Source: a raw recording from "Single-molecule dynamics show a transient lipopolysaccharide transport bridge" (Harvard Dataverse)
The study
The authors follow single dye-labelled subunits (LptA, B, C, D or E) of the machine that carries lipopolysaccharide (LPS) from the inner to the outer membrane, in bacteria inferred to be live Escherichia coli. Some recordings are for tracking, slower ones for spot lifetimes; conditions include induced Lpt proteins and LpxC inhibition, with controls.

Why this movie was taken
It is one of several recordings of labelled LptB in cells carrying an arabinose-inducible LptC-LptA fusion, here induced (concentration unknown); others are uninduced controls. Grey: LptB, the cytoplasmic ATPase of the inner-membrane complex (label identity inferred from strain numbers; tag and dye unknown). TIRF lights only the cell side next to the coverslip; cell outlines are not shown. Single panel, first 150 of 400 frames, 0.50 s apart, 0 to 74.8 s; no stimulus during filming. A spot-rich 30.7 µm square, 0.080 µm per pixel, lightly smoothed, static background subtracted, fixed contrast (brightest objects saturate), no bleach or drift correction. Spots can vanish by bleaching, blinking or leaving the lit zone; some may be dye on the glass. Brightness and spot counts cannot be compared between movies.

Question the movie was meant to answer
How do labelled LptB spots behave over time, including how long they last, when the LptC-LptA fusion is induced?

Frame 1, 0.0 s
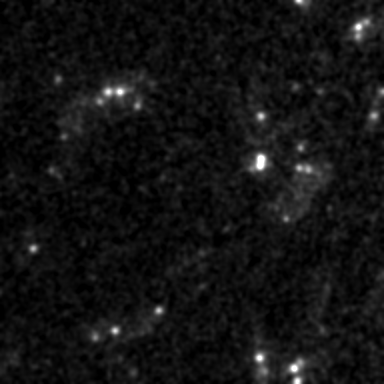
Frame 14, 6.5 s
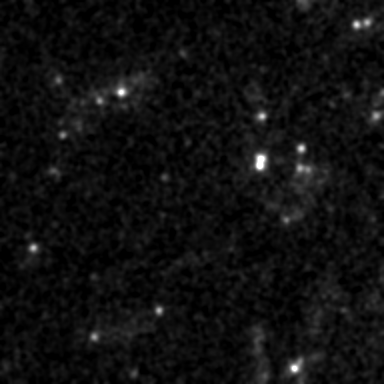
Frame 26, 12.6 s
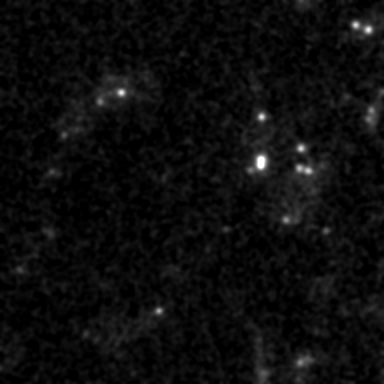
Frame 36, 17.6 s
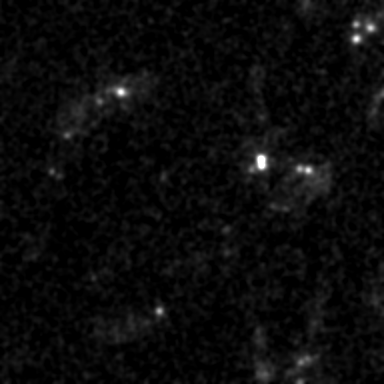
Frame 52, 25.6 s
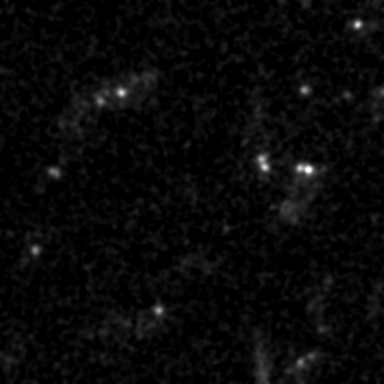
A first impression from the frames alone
LptB signal switches among about three fixed sites, and one site is reused after about 40 s. Across the sampled frames LptB falls mainly on three places about 1 to 1.6 µm apart. One is used through much of the first 50 s and again from about 67 s. A second is lit at about 12 to 19 s and again, at the same place within about 0.2 µm, at about 59 to 66 s. A third is lit at about 8.5 s, 17 to 23 s and 29 to 47 s, with some scatter. All three are lit together at 17.1 to 17.6 s, so one hopping molecule cannot explain everything. The notes described separate hops, replacements and flickers; over the whole movie they look like a small set of places with memory. Long-lived outer-membrane positions (for example LptD/LptE) that recapture successive inner-membrane complexes would do this. So would three fixed molecules with long dark states, or dye on glass.

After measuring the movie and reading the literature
One LptB stop reused once, possibly by chance
In one bacterium a labelled LptB spot reappeared once, after about 39 seconds of darkness, within about 0.1 micrometre of where an earlier spot had paused, but a return this close somewhere in this cell would arise by chance about 15 times in 100, and the other two supposed fixed sites are wandering spots.

LptB belongs to the inner-membrane motor of LPS export. If outer-membrane docking places last, successive LptB complexes might stop at the same spots. The first reader proposed three such places in one cell.

The main limit comes first. Only one of the three places is tight and reused, and only once. Random placement of the nine pauses found in this cell gives a return at least that close in 14.7% of trials. The tests that would identify the cause, an LptD marker and dark times in fixed cells, cannot be run here.

What is seen is nevertheless real. A bright spot sat at the right-hand place from 12 to 20 s and again from 60 to 66 s. In between it was detected in none of 75 frames, whereas planted spots of half the real brightness were found in all 75. The two positions differ by 104 nm raw and by 38, 70 or 76 nm after correction with each of three reference spots; the intervals exclude zero. They are close but not the same point.

The first visit began with a bright spot that moved about 0.3 um into place, which argues against dye on glass and against a molecule that never moved. The upper-left spot wanders over 0.94 by 0.92 um and the lower one over 0.65 by 0.75 um. In the reader's favour, the upper-left spot paused twice within 51 nm, in frames 94-102 and 133-147, but this pair is lost at a stricter threshold. The reader is right that all three regions are sometimes lit together. The right and lower regions weakly exclude each other (p about 0.05 in one of three pairs tested), and total signal is not conserved.

Across this movie returns exceed a rough chance estimate, 2-3 against 0.31-0.37, or 7 against 0.76 with looser settings. The other five movies gave one event, in an induced one, and which events appear depends on settings. Repetition and any effect of induction remain open. The excerpt omits frames 151-400.

The best account is wandering, pausing and blinking, with one coincident or same-molecule return; a lasting docking place is about 10% likely. The source paper could not be opened. The nearest paper opened shows TolA taking on outer-membrane protein mobility once bridged; beyond it, only one chance-compatible LptB return is left as new.

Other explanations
1. Lasting outer-membrane position (LptD/E or a protein island) that recaptures LptB complexes: about 10%. FOR: close return, arrival by movement, weak B-C exclusion, excess of returns in this movie. AGAINST: one return in one cell, 14.7% by chance; offset not zero; A and C not fixed; no clear repetition; no LptD marker.
2. One labelled LptB held at B with a 39 s dark state, plus separate wandering spots: about 20%. FOR: same place, similar brightness, abrupt start and stop. AGAINST: the first visit moved in from 0.3 um away; blinking cycles in the paper read are of several seconds and for other fluorophores.
3. Dye on glass: about 3%. AGAINST: arrival by movement, position within the cell's haze.
4. Drift, splicing or processing: about 2%. Reference shifts are under 1 px. Smoothing cannot create a return 39 s later; static background subtraction cannot create on-off events. The crop cuts away the surroundings and the excerpt omits frames 151-400, so further visits could not be checked.
Two tests that would decide (LptD in a second colour; fixed-cell or bare-glass dark times) cannot be run on these data.

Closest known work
Nearest opened: PMC5852019 (keyword passages), E. coli: inner-membrane TolA takes on the restricted mobility and clustering of outer-membrane proteins once colicin E9 bridges it to them; the discussion names the LPS secretion pathway as a possible similar case. Same: inner-membrane protein held by an outer-membrane partner. Differs: Tol, not LptB; no reuse of one place in the passages read. Left as new: only a single, chance-compatible LptB return.
PMC5147803 (opened, keyword passages): single-molecule tracking of FepA and TonB, confined to radii of 0.18 and 0.27 um. Same: confinement in both membranes. Differs: proteins; no site reuse in the passages read.
PMC7536177 (opened, keyword passages): fluorophores with blinking cycles of several seconds; the technical rival. Differs: other fluorophores, shorter times.
PMC11912417 (opening of abstract only): immobile LPS and outer-membrane proteins in growing E. coli; no recapture described there.
PMC10842706 (source): could not be opened.

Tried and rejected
My first estimate that a return like B's would occur by chance in only a few per cent of such cells was wrong: simulation gives 14.7%. Single drift value: replaced, because the corrected offset depends on the reference spot (38-76 nm). Drift as cause of the return: rejected. Conserved total from hopping molecules: not supported. A-B and A-C exclusion: none. Whole-track return excess: includes broken or reoccupied persistent spots, replaced by checks. Reference lookup in a check used wrong coordinates, redone in checks.

